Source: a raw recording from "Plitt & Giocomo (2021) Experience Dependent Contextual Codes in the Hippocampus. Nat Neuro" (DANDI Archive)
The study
Head-fixed mice run virtual linear tracks whose appearance blends between two extremes (morph 0 and 1) while hippocampal CA1 is imaged through a cannula. Rare-morph mice train largely on the extremes, frequent-morph mice on all blends. It asks how prior experience shapes the coding of position and context.

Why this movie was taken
One of many sessions collected to compare groups; not chosen for its content. Awake male rare-morph mouse R3 (CaMKII-cre), two-photon imaging of GCaMP6f in excitatory neurons of the CA1 pyramidal layer; brighter means higher calcium. Left: fluorescence. Right: rise above each pixel's clip median divided by local noise; bright spots are active cells, fine speckle is noise. 140 frames, about 0.32 s apart, 0 to 44.95 s; scale not recorded. Laps: 22 (morph 0) to 1.0 s; 23 (morph 1) 2.8-14.0 s; 24 (morph 1) 15.7-26.3 s; 25 (morph 0) from 37.0 s. Reward 8.3 s. Licking 6.7-10.5, 21.6-23.8, 42.3-42.8, 44.2-45.0 s. Running is slowest at 8-10 s (2 cm/s), also slow at 22-24 s (15 cm/s). Five raw frames averaged per frame, pixels binned, rigidly aligned, smoothed over time; brief events are blurred. Bleaching uncorrected.

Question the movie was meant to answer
Which cells become active, when, and does their activity relate to track position, track identity, running or reward?

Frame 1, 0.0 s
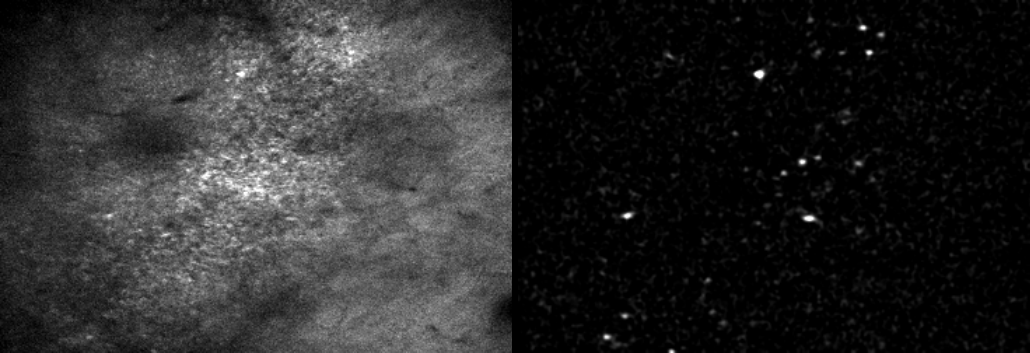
The pyramidal cells of CA1 are being watched in a running mouse, and at this moment only a small, scattered subset is active. Their cell bodies fill the grainy band crossing the field obliquely, where the focal plane cuts the curved pyramidal layer. The smoother tissue on either side is probably neuropil of the neighbouring strata, and the dark patches are probably blood vessels or their shadows.

When a pyramidal cell fires, especially in bursts, calcium enters and GCaMP6f brightens, then fades over hundreds of milliseconds. In other recordings, many CA1 cells are place cells, firing in a restricted stretch of track and often changing their firing when the context changes. The laps here switch from morph 0 to morph 1 and back, so they test whether the same cells return by position, by track identity, or with slowing and reward.

The mouse is finishing lap 22 (morph 0). About a dozen compact spots stand above their own baseline, strongest in one cell toward the upper part of the band and in an elongated one lower down with a faint curved extension, perhaps a process. Active cells are widely separated among silent neighbours, as expected of sparse CA1 coding. They could be late-track place cells, but one frame cannot show tuning, and some calcium may remain from earlier firing.

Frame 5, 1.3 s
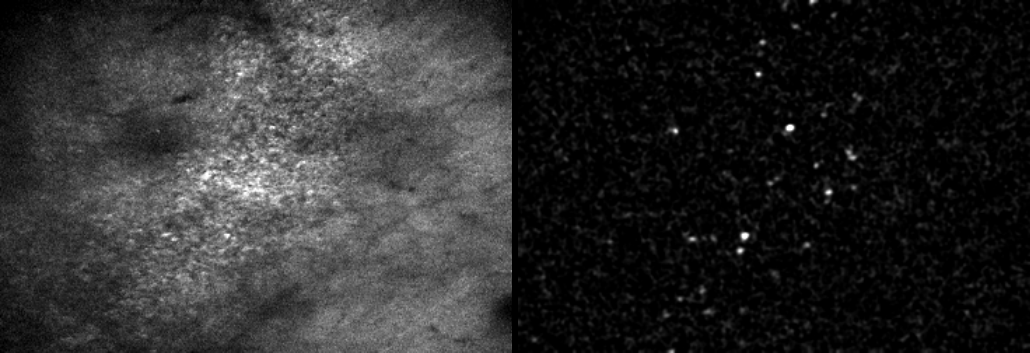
The active set of pyramidal cells is turning over as the mouse leaves lap 22 and enters the gap before lap 23. The strong cell in the upper band stays bright until the lap ends at 1.0 s and is only a weak spot by 1.3 s. The elongated cell with the faint extension, and another bright cell across the band from it, dim by 1.0 s and are gone by 1.3 s, as expected when firing stops and GCaMP6f calcium decays.

Other cells replace them. One in mid-band begins rising at 0.6 s, before the lap ends, and a close pair lower down follows from about 1.0 s. The handover is therefore staggered across the lap end, which could be place fields following one another or a response to the track ending; temporal smoothing blurs exact onsets.

A small cell or process also lights up within the large dark patch, so that patch is more likely a shadow over tissue than an open vessel.

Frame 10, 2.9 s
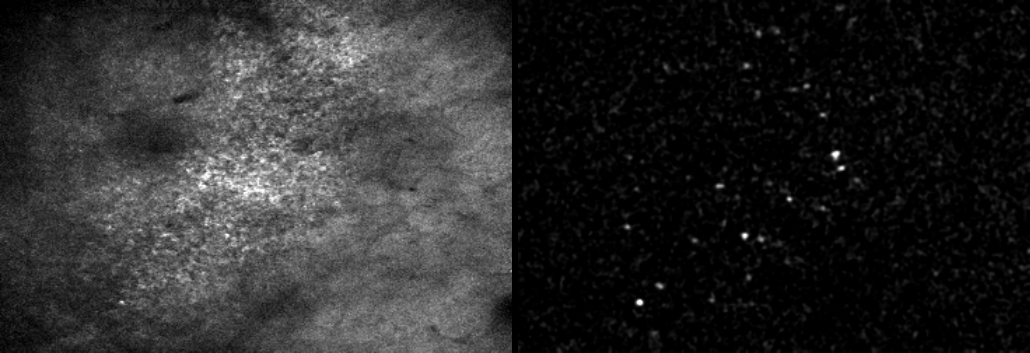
CA1 activity keeps passing between pyramidal cells through the gap between laps, so the network does not fall silent when the track is absent. The mid-band cell that rose at the end of lap 22 fades by 1.9 s. A cell near the top of the band is strong from 1.9 to 2.6 s, then nearly gone at 2.9 s, confining its strong activity to the gap.

The brighter member of the lower pair behaves differently: its partner fades by 1.6 s, but it dims around 1.9-2.3 s and brightens again at 2.6 s. That rebound suggests renewed firing rather than one slow calcium decay.

As lap 23 (morph 1) begins at 2.8 s, a new set appears. Two neighbours on the band's far flank strengthen from 2.6 s, and a cell at its lower end lights up abruptly at 2.9 s. These could be start-of-track place cells or cells responding to the track's appearance; smoothing may advance their apparent onset. Lap 24, also morph 1, and lap 25, morph 0, will help separate position from identity.

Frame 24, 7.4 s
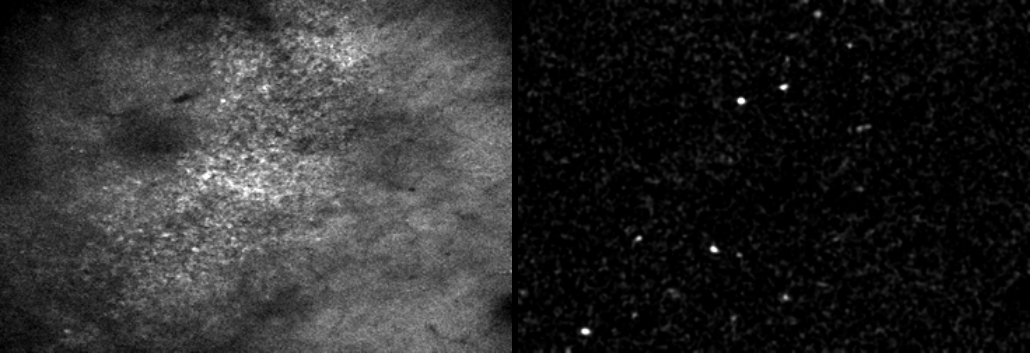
Successive small groups of CA1 pyramidal cells carry the mouse through lap 23 (morph 1), and then the active set thins as it slows and starts licking. The far-flank pair and the lower-end cell that marked the lap start fade by 3.6-3.9 s and are gone by 4.5 s. A group low in the band follows at 4.5 s, more scattered cells at 5.2 s, and a mid-band pair with a strong far-flank cell at 5.8 s. This is what a series of place fields would produce, though one lap cannot separate position from time or track identity. One lower-band cell is bright at 4.5 s, faint at 5.2 s and bright again at 5.8 s, so it probably fired twice.

The active set halves between 6.1 and 6.8 s, as running drops from 66 to about 24 cm/s and licking begins at 6.7 s. One upper-band cell, on from 6.1 s, stays bright to 7.4 s; a second is fading by 7.1 s while its close neighbour takes over. A lower-band cell strengthens throughout, and one at the band's lower end flares at 7.1-7.8 s. The persistent upper cell rises before licking and before reward at 8.3 s, so reward cannot have triggered it; slowing, approach position or anticipation could.

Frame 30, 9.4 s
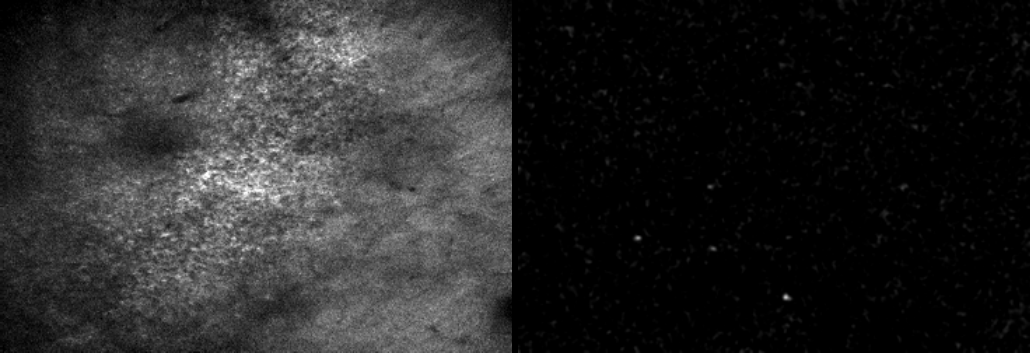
CA1 activity moves to a small lower-band group as the mouse slows, then thins to near quiet. The two strong upper-band cells fade at different rates, one by 8.1-8.4 s, the other only by 9.1 s. Meanwhile, one lower-band cell strengthens from 7.4 to 8.1 s, another from 7.8 s, and a third is clear at 8.1 s. All precede the reward at 8.3 s, so approach position, slowing or anticipation fits better than reward delivery. Only a weak cell beside the established lower one emerges around 8.4-8.7 s, and it could be reward-timed.

By 9.4 s two of the early-rising lower cells remain the clearest, perhaps still firing because the nearly stationary mouse lingers in their fields. The quiet matches lower place-cell firing at rest known from other recordings, and I see no synchronous burst. The whole field dims by about 2% at this moment, but cells judged against their immediate surroundings still fall from about eight active at 8.7 s to two, and the layer's structure stays in focus, so most of the silence is probably a real drop in firing.

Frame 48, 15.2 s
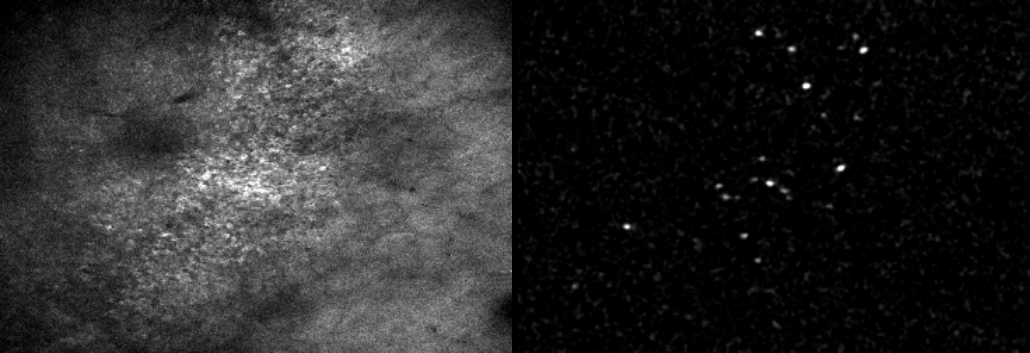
The CA1 population comes out of its quiet spell as the mouse runs on from the reward site. At 10.3 s, as licking ends, the two lower-band cells still stand out almost alone, although field brightness has recovered, so the quiet is not just dim background. By 11.3 s both are gone and more than a dozen others are active, brightest in a mid-band cluster. This fits the two cells being tied to the place where the mouse paused, though firing linked to immobility or licking would look the same.

Activity then turns over quickly. One lower-band cell, moderate at 11.3 s, becomes bright enough at 12.3 s to show in raw fluorescence and is gone by 13.3 s, probably a burst followed by calcium decay. A far-flank pair follows at 13.3 s, consistent with late-track place fields.

After the lap ends at 14.0 s, CA1 calls back cells from the previous gap. By 15.2 s the top-of-band cell that was confined to that gap is rising again, about as long after lap end as before, with near-flank, mid-band and far-flank cells also seen then. Lap 22 was morph 0 and lap 23 morph 1, so this gap pattern does not depend on the track just left.

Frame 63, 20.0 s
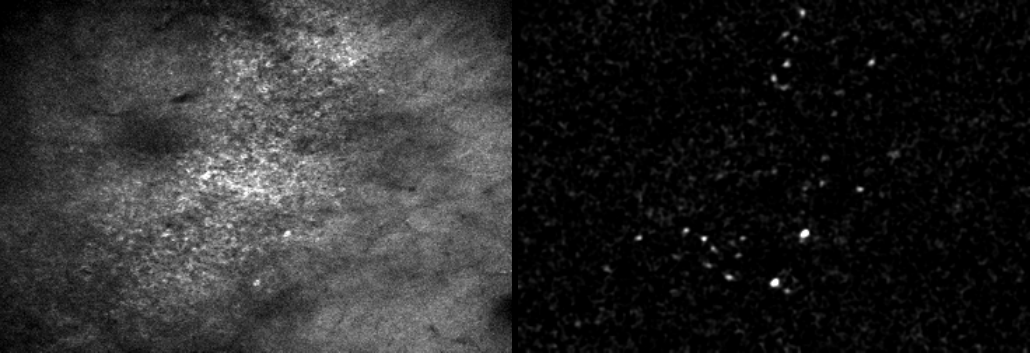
As the mouse enters lap 24, CA1 swaps its gap ensemble for a replay in order of the cells that opened lap 23, the same morph 1 track. The upper-band cells active at 15.2 s have gone or faded by 16.2 s, when two neighbours at the band's lower end and a mid-band cell are bright instead. The two lower-end cells are the same two that lit at the start of lap 23. The match continues through scattered cells at 17.5-18.4 s to a strong upper-band cell at 19.4 s: 32 of about 50 cells active over roughly the first 220 cm are shared, and they typically peak within about 12 cm of where they did before. This is a repeating place sequence, although the mouse ran at similar speed both times, so elapsed time fits too.

Then the laps part. By 20.0 s, at about 260 cm, two lower-band cells that were silent throughout lap 23 are bright enough to show in raw fluorescence. In lap 23 the mouse had slowed here and was rewarded at 247 cm; now it is only beginning to slow, so behaviour or expectation may reshape the code. A cell from that pause returns weakly nearby, which favours a place field for it. All precede licking at 21.6 s.

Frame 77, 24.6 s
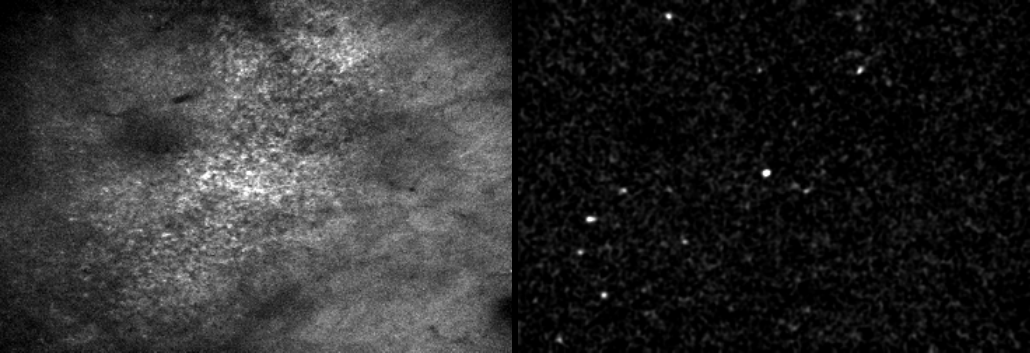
CA1 repeats its active-then-quiet pattern in lap 24, and this time no reward is delivered. One of the two bright lower-band cells is fading by 20.7 s, before licking starts at 21.6 s. The other is still bright then, joined by a tight group of neighbours and one strong upper-band cell. Nearly all are gone or very weak by 21.7 s, so a brief pre-lick place code, slowing or anticipation fits better than a licking response. Almost none of these cells preceded licking in lap 23, so there is no common pre-lick ensemble.

During licking, only a few cells stand out: one near the band's lower end at 21.7-22.3 s and an upper cell peaking at 22.3 s. That upper cell is the one that stayed bright through slowing and licking in lap 23. It fired then at about 190-247 cm and now at about 320-340 cm, so it follows slowing or licking rather than a fixed place.

By 23.0-23.9 s the population is almost silent while the mouse is slow. Reward is therefore not needed for the quiet, and background signal stays near its usual level, so dimming does not explain it. At 24.6 s, after licking ends, activity returns in scattered cells. A mid-band cell, rising since 23.0 s, is now strongest.

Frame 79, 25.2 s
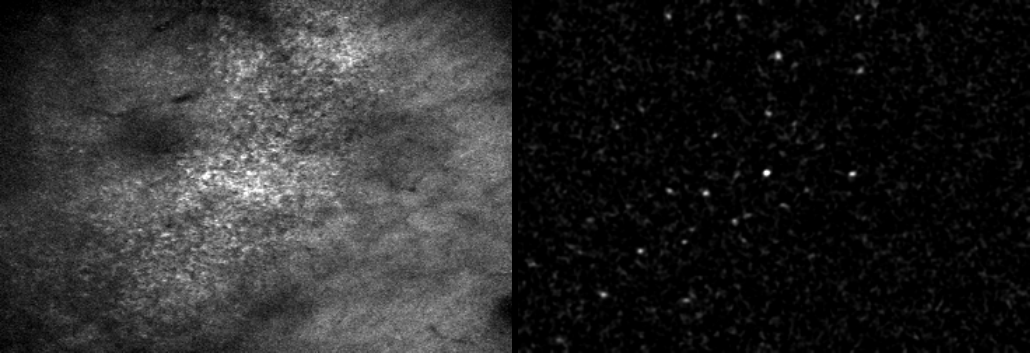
CA1 is handing activity on again as the mouse runs through the last part of lap 24, with no reward given. Several cells on the near flank of the band that came on after licking hold or brighten slightly at 24.9 s, then drop together: by 25.2 s one is nearly gone, and another lower down and one near the top edge are weak. Most of that loss falls within one 0.3 s step, so their firing probably stopped shortly before.

Their replacements are spread across the band. A lower-band cell starts at 24.9 s and strengthens, and by 25.2 s an upper-band cell, a mid-band cell and a far-flank cell are clear. Rises and falls occurring together indicate turnover rather than a global dimming. The strongest mid-band cell outlasts them, though smaller by 25.2 s; since it began rising during licking, it could have a broad field or fire repeatedly.

The far-flank cell is not one of the pair seen late in lap 23, and the population here does not resemble the one at the same place, about 400 cm, in that lap. The morph 1 sequence shared earlier has therefore not resumed; the different stops, or the missing reward, may have set the two laps apart.

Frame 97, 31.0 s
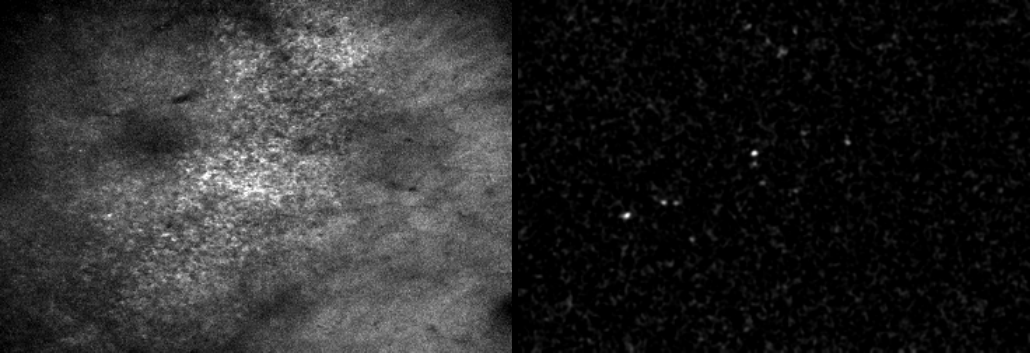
CA1 replays its gap pattern after lap 24 ends at 26.3 s, then moves on to other cells although there is no lap to run through. At 26.2 s a few upper-band cells dominate, three of them also active at the end of lap 23, so the morph 1 code has realigned at the track's end. Between 26.8 and 28.8 s the cells match those of the two earlier gaps at similar delays; five are common to all three. One is a far-flank cell that came on as lap 23 began. It fires here about 1.8 s after lap end with no lap starting, so it marks the gap rather than the start of the track.

The earlier gaps lasted about 1.7 s; as this one continues, new cells follow and the active set shrinks from about 15 to five. On the band's near flank, one lower cell hands over at about 28-29 s to its neighbour, which stays active to 31.0 s and had also fired at the end of lap 22. A second lower cell flares at 29.8-30.7 s and fades by 31.0 s.

Track positions cannot explain this. Self-motion, distance run or elapsed time since lap end might: in other work CA1 cells tile delay periods in order (PMC12588557). The mouse runs at about 60 cm/s without licking throughout.

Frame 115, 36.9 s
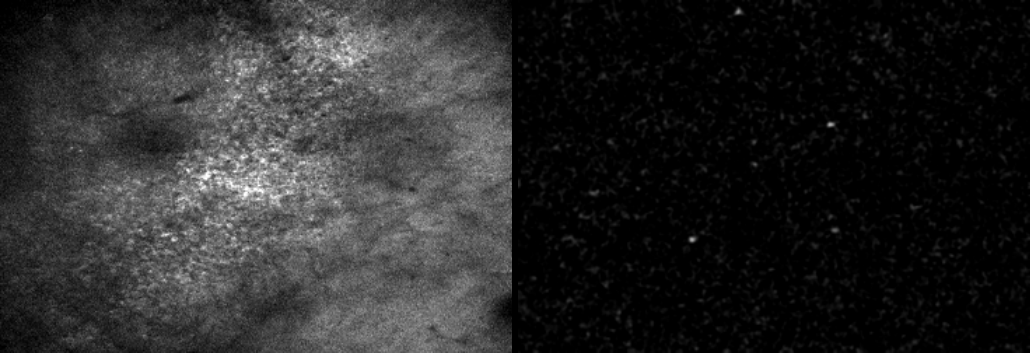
CA1 stays sparsely active through the rest of the unusually long gap after lap 24, with a few cells at a time carrying most of the signal. The cells prominent at 31.0 s have largely faded by 32.0 s, when one upper-band cell is bright enough to show in raw fluorescence, probably after a burst. It is nearly gone by 33.0 s, when another cell near the top dominates.

The lower-band cell that flared at about 30 s behaves differently: not evident at 32.0-33.0 s, it is strong again from 34.0 to 35.9 s and fading by 36.2 s. That outlasts the decay of a single brief burst, so it probably kept firing. A near-flank cell bright at 27.8-28.5 s also returns at 35.9-36.2 s. Cells coming back within one gap argue against a simple sequence in which each marks a single elapsed time.

Only about two to seven cells are active at once, although the mouse runs at 58-68 cm/s and no licking is recorded. Neither slowing nor licking is therefore needed for such sparseness; missing track cues or disengagement between laps might contribute. By 36.9 s only weak cells remain, and lap 25 (morph 0) is about to begin.

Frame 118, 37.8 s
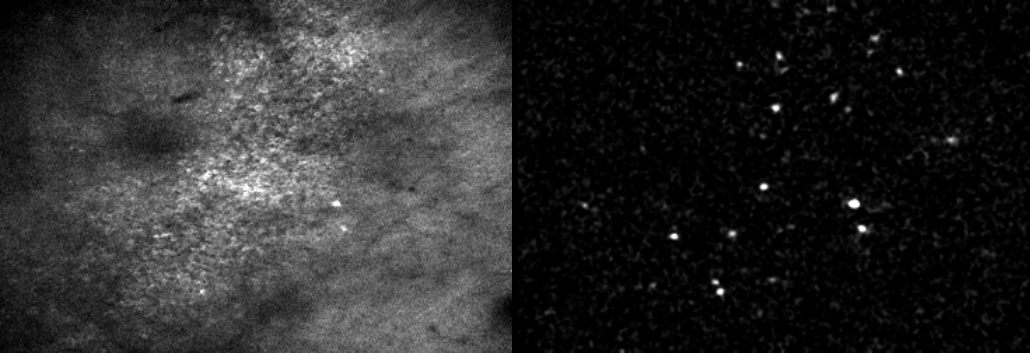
CA1 pyramidal cells are recruited together as lap 25 (morph 0) begins, ending the sparse gap. The weak cells of 36.9 s fade by 37.2-37.5 s, while new ones, barely detectable at 37.2 s, just after the lap starts at 37.0 s, number nearly twenty by 37.8 s. Two far-flank neighbours rise most steeply, and both show in raw fluorescence by 37.8 s, probably from bursts.

Turnover has already begun within this group. In a close pair at the band's lower end, the brighter member switches between 37.5 and 37.8 s, and a cell near the top wanes as others strengthen.

These are not the cells that opened laps 23 and 24. Far-flank and lower-end cells were active there too, but at clearly different places in the layer; those cells are silent now, and the new pair was silent then. The same distance along the track thus calls up a different ensemble on morph 0 than on morph 1, as expected if CA1 remaps between the two tracks. The long gap or drift over time are alternatives. The near-joint onset fits start-of-track place fields or a response to the track appearing; a brief synchronous network event is also possible, since smoothing hides fine timing.

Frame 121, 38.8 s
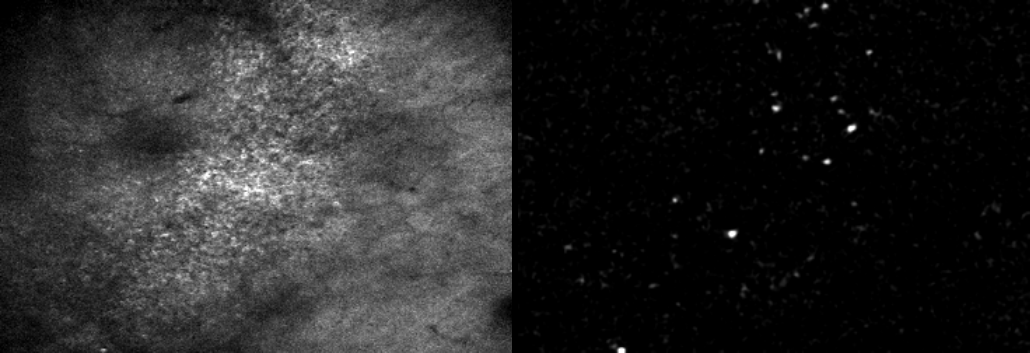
CA1 pyramidal cells pass activity from the lap-start group to later cells within about a second of running into lap 25 (morph 0). The two far-flank neighbours are still strong at 38.2 s; the weaker one nearly fades by 38.5 s and the brighter by 38.8 s, as expected if firing stopped and GCaMP6f calcium decayed. The lower-end pair goes too, one member by 38.2 s, the other almost gone by 38.5 s.

Other cells follow their own timing. Two upper-band cells strengthen at 38.2 s, hold, then drop at 38.8 s. A lower-band cell, weak at 37.8 s, climbs and stays bright, while a far-flank cell higher up is first clear at 38.5 s and strong by 38.8 s.

These staggered peaks fit successive early-track place fields better than the single synchronous event I considered earlier, though elapsed time since lap onset would look similar. Background speckle falls as well, so reduced neuropil signal may exaggerate the thinning.

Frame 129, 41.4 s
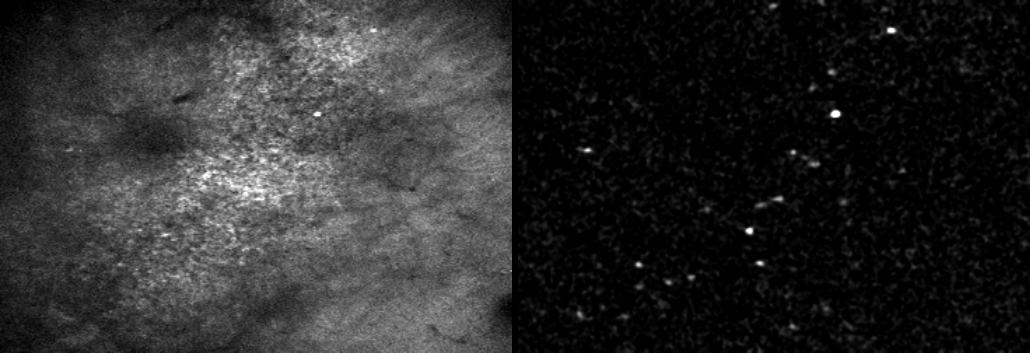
CA1 keeps relaying activity through small pyramidal cell groups as the mouse runs on through lap 25 (morph 0) and begins to slow. The lower-band and far-flank cells that dominated at 38.8 s peak out of step: the lower one is already dim at 39.1 s while the other stays strong, and both have faded by 39.8 s. By then cells near the top and low in the band have replaced them, along with an elongated structure beside the dark patch, outside the main band, which may be a process or an out-of-layer cell.

In mid-band, a spot weak at 40.1 s becomes two-lobed and bright at 40.4 s, probably two adjoining cells, and has nearly faded by 41.4 s. An upper-band cell, weak at 40.4 s, is strong enough to show in raw fluorescence at 41.1-41.4 s, suggesting repeated spikes. A cell near the upper far flank joins it abruptly at 41.4 s.

Successive morph 0 place fields could explain most of this relay, since almost none of these cells fired in laps 23 or 24. The upper-band cell is an exception. It also fired in lap 24 (20.4-21.0 s), again as the mouse slowed before licking but about 80 cm farther along, so it may signal slowing or anticipation on both tracks. With one such cell, chance is possible.

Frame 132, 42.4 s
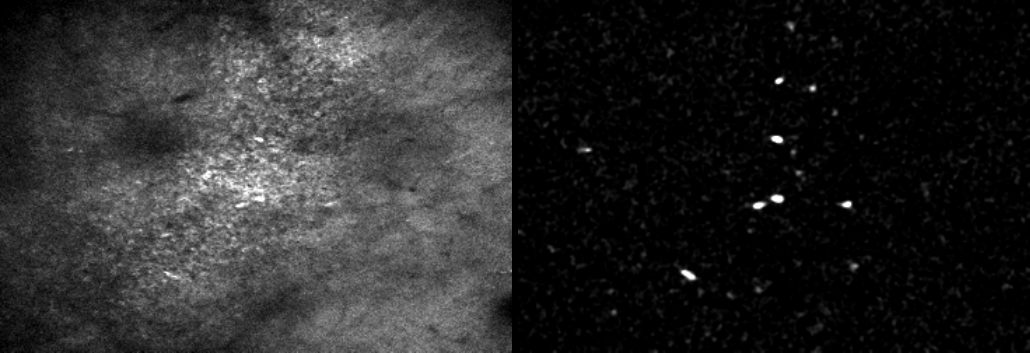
CA1 pyramidal cells hand activity from one strong group to another as the mouse, already slowed, begins licking in lap 25 (morph 0). The upper-band cell that was bright at 41.4 s dims step by step and is nearly gone by 42.4 s. The cell near the upper far flank stays strong until 41.7 s, then fades, so the two stopped firing at different times.

Their replacements are staggered too. A mid-band cell and a lower-band cell, both weak at 41.4 s, are bright by 41.7 s; the lower signal then becomes elongated, perhaps from a process or an adjoining cell. A far-flank cell climbs by 42.0 s, when two upper-band cells also appear. All are already rising before licking at 42.3 s, when running has dropped from 55 to about 22 cm/s, so slowing, approach position or anticipation fits better than licking as the trigger. They are not the cells that surrounded lick onset in laps 23 and 24, so the code here stays specific to this lap.

The mid-band cell's neighbour, weak until 42.0 s, brightens sharply by 42.4 s. That could be lick-related, but smoothing prevents a firm ordering.

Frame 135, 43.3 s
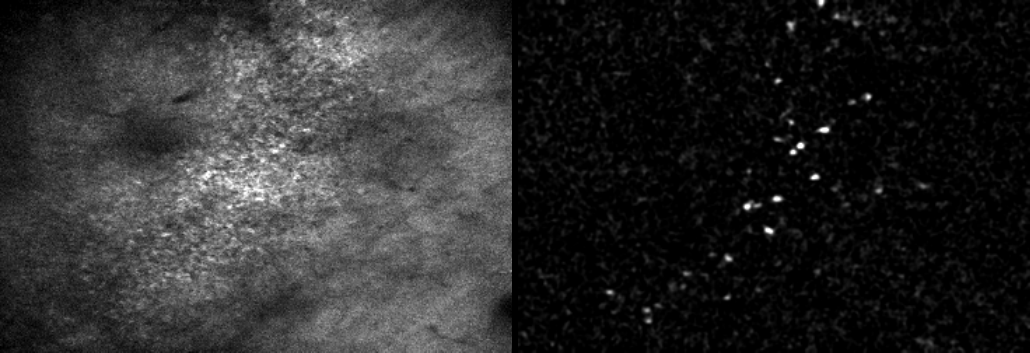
CA1 swaps the group active at lick onset for a larger, more scattered one as the short lick bout (42.3-42.8 s) ends, without passing through the near silence of laps 23 and 24. The far-flank cell, the elongated lower-band signal and one strong mid-band cell fade at staggered times through 43.3 s, while another mid-band cell is smaller but still bright, so firing did not stop all at once.

Replacements come quickly. Two adjoining mid-band cells, faint at 42.7 s, are clear by 43.0 s, and at least three more cells weak or barely detectable then are bright by 43.3 s. Lower in the band, one cell gives way to its immediate neighbour, so adjacent cells are keeping separate timing. Active cells rise from about 15 at 42.7 s to 25 at 43.3 s, the most at any point so far.

The mouse has slowed here too, to about 22 cm/s before licking and 30 cm/s now, but not to the 2 and 15 cm/s of the earlier quiet spells, and it licked for half a second rather than two or more. Moderate slowing with brief licking is therefore not enough to silence CA1; deeper slowing or longer licking may be. The newcomers could be place cells for the next stretch or cells linked to the end of licking.

